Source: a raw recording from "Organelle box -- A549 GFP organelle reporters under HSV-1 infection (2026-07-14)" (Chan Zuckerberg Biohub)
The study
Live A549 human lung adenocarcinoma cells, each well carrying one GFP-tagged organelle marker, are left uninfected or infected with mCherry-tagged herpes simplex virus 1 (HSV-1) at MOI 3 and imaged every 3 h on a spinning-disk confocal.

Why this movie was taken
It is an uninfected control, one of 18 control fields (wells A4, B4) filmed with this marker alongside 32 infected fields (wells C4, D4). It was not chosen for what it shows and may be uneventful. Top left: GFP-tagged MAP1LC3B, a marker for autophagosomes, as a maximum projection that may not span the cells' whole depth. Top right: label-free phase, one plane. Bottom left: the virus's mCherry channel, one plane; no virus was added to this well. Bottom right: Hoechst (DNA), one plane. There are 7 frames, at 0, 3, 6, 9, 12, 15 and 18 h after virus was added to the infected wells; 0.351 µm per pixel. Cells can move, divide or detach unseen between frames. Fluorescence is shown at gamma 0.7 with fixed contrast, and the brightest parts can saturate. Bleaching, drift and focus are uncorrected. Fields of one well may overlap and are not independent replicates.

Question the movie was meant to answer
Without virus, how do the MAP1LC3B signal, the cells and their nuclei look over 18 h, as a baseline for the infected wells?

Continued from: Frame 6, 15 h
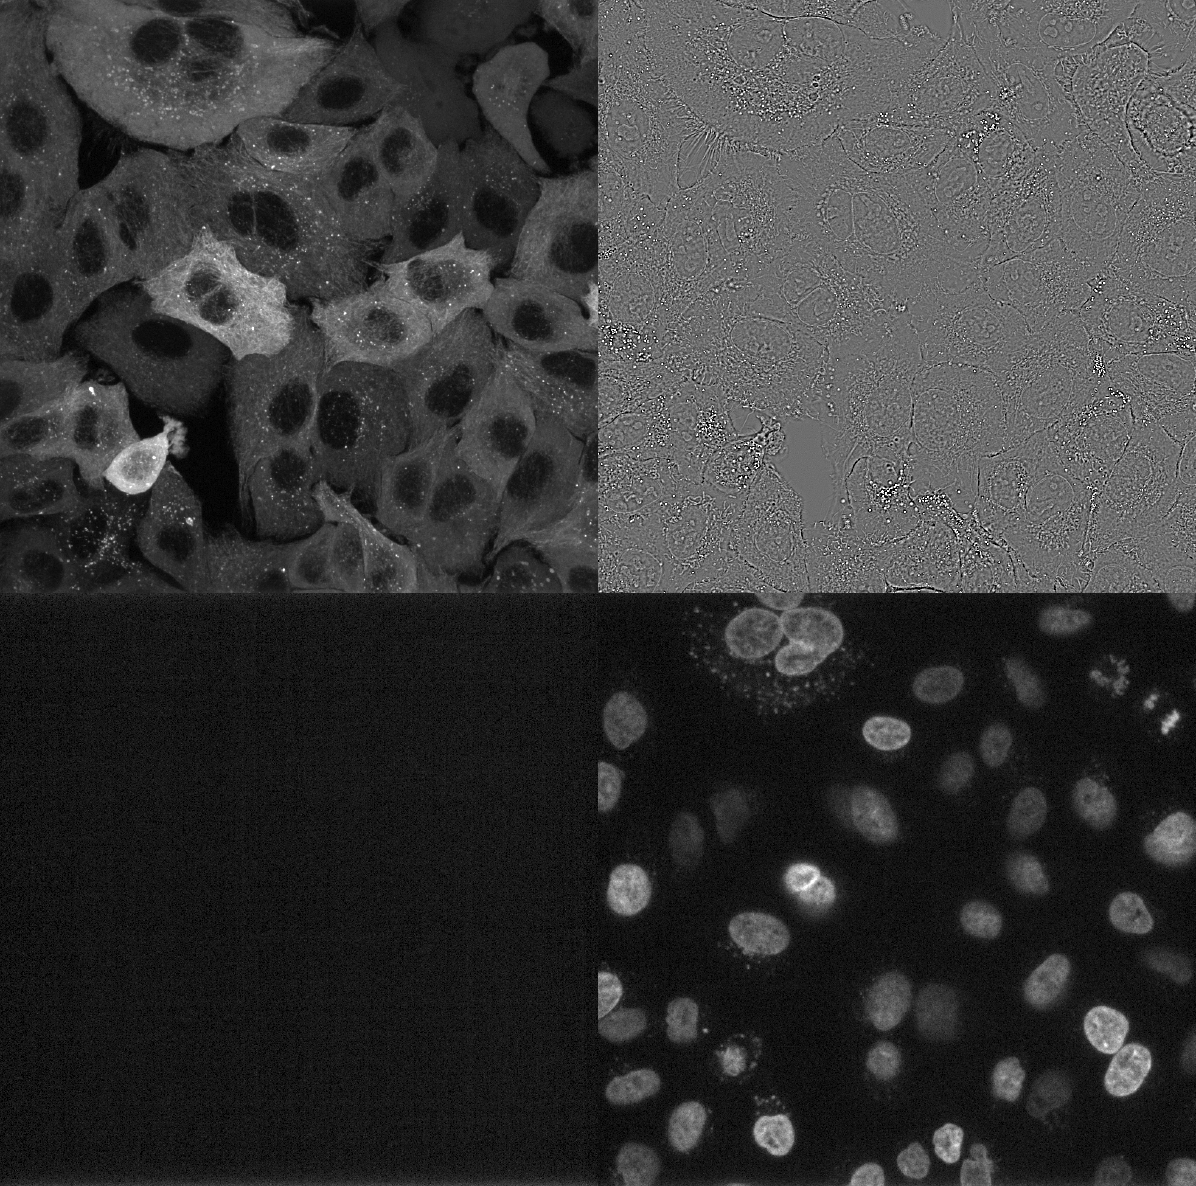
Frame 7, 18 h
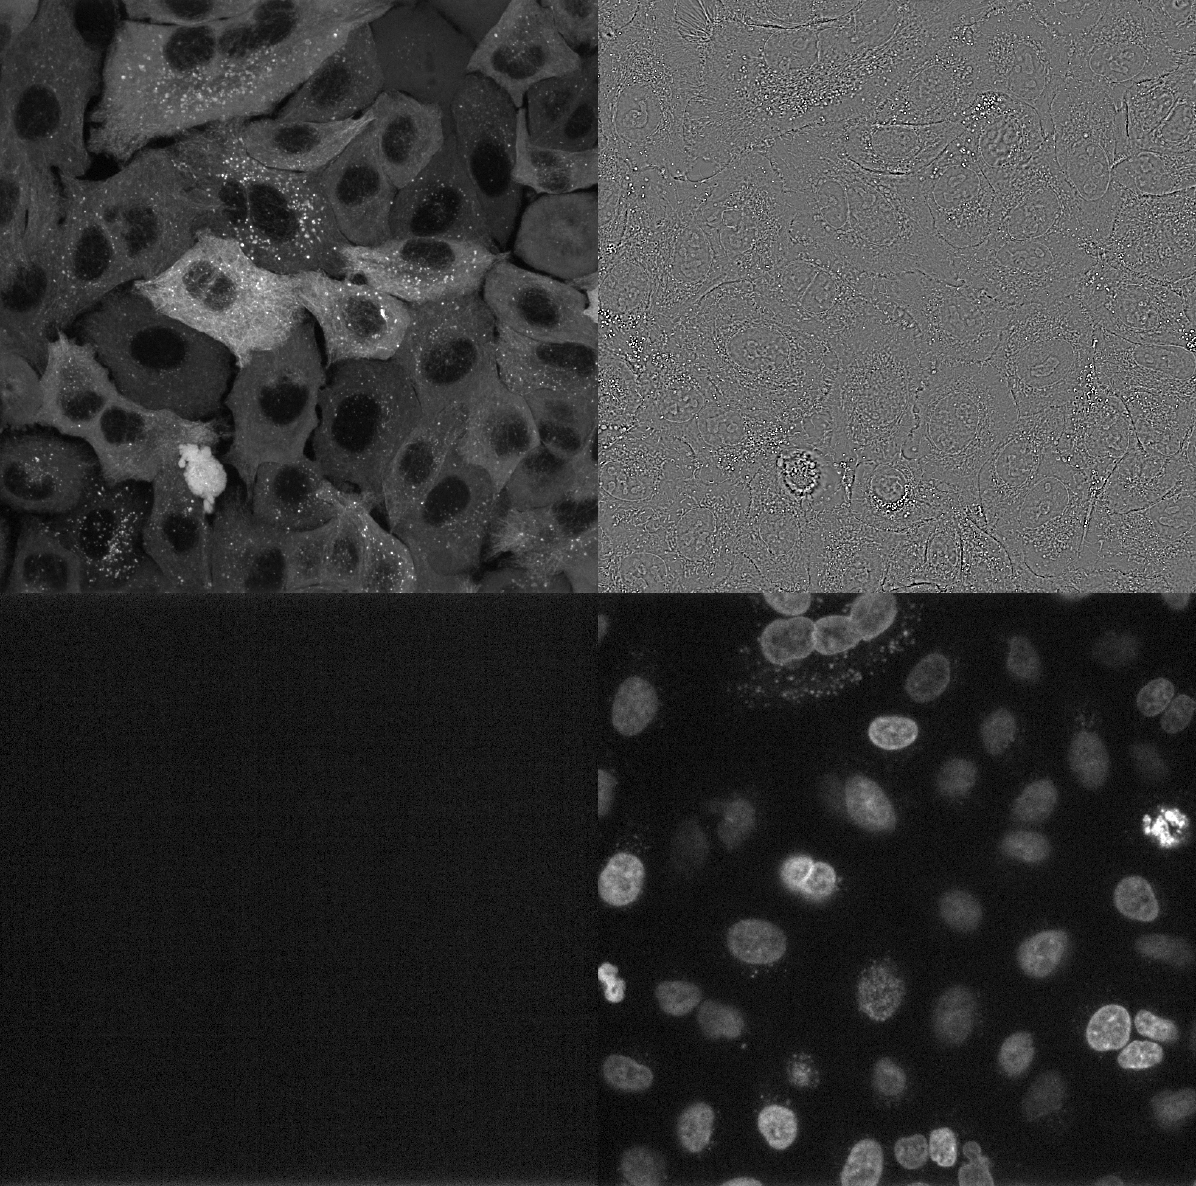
The uninfected cells keep proliferating, while autophagosome-like puncta have become prominent in some of them. At the right edge, a cell has rounded, LC3B fills its nuclear area and its DNA is clumped, as in prometaphase; a cell at the left edge also has condensed chromatin. A nucleus near the former gap has turned granular but still excludes LC3B, so it is probably entering prophase. A small-nucleus pair lies where the upper-edge anaphase cell was, so it completed division, and a lower-right neighbour has also left a pair. The upper-edge prometaphase cell very probably divided too: two cells of matching LC3B brightness now stand apart, still joined by a thin strand.

A large, filament-rich cell with two touching nuclei, which borders the bright binucleate cell, now has many large perinuclear puncta, and a dim cell at the lower left is also densely punctate, whereas the bright binucleate cell remains mostly diffuse. Neighbours share one medium, so more formation, slower clearance or vesicle clustering probably varies by cell.

The brightest cell is now a blebbed, refractile ball. Its DNA was always grainy and fairly faint, but the nucleus has shrunk to about 40 µm² from about 60 µm² and no longer shows as a gap in LC3B. Death looks likelier than before, although rounding out of focus could contribute. mCherry stays at background, so puncta surges, mitotic LC3B redistribution and occasional blebbing belong to the virus-free baseline.

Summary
Uninfected A549 cells run basal autophagy while they grow, move and divide. LC3B is diffuse until autophagosome membranes recruit it into puncta, which fusion with lysosomes is known to clear. From 0 to 18 h puncta rose and fell cell by cell. In the three-nucleus cell they declined to 6 h and rose from 9 h on; by 18 h they were also dense in a dim cell at the lower left and in the large two-nucleus cell bordering the bright binucleate one, which stayed mostly diffuse.

Division continued throughout. Two pairs of late-mitotic daughters at 0 h had smooth nuclei by 3 h. A metaphase cell at 9 h was replaced by two cells by 12 h, as was a large dim cell, and a prometaphase-like cell at 12 h by two cells at 15 h. At 15 h neighbouring cells were in prometaphase and probable anaphase, and more mitoses followed at 18 h. LC3B spread into the former nuclear region in mitosis and was excluded again in interphase daughters. Visible nuclei increased from roughly 35 to about 57, and the gaps nearly closed.

The brightest cell repeatedly contracted and re-extended, ending as a blebbed ball with a shrunken nucleus, possibly dying.

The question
The movie answers this partly. Without virus, most nuclei stay oval and exclude LC3B, mitosis continues, mCherry stays at background in every frame, and LC3B ranges from diffuse to strongly punctate (compare 0, 9 and 18 h). Mitotic chromatin (9, 15 and 18 h), blebbing and late puncta therefore need no HSV-1.

The movie does not establish a well-wide LC3B trend: expression varies widely, and focus and bleaching are uncorrected. In this field and two other control fields, one from the other well, puncta per cell-covered area were highest at 0 h and lower from 6 h as cells spread, with a slight upturn at 18 h; flattening, focus and bleaching could all contribute. Infected wells should therefore be compared at matched times, not with 0 h. Puncta cannot separate formation from slow clearance, and 3 h gaps hide most divisions. Quantifying all 18 control fields, grouped by well, would give a firmer baseline.

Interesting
1. One daughter present at 0 h appears to enter prophase at 18 h (granular chromatin, LC3B still excluded), while its sister's nucleus stays smooth at similar Hoechst brightness. This suggests a cycle near 18 h with sisters out of step. I am moderately sure of the lineage, less of prophase. Imaging every 10 minutes with a cell-cycle reporter would test it.

2. LC3B filaments disappeared in the cell entering mitosis at 12 h and were faintly back in its daughters at 15 h. LC3 is known to bind microtubules (PMC2843706), so it may mark interphase ones here; I am fairly confident of the loss, less of the recovery and the cause. Tubulin co-labelling, nocodazole and a lipidation-defective LC3B G120A would test it.

3. The three-nucleus cell keeps cytoplasmic Hoechst specks throughout, as does the brightest cell. In the three-nucleus cell, about a quarter lie within 0.9 µm of an LC3B punctum, somewhat more than the eighth or so expected by chance, so most do not coincide. They could be dye-loaded lysosomes, mitochondrial DNA or DNA within autophagosomes. True overlap is unproven, because LC3B is a projection and Hoechst one plane. Matched z-stacks with LAMP1 and TFAM, plus bafilomycin to test clearance, would help separate these.

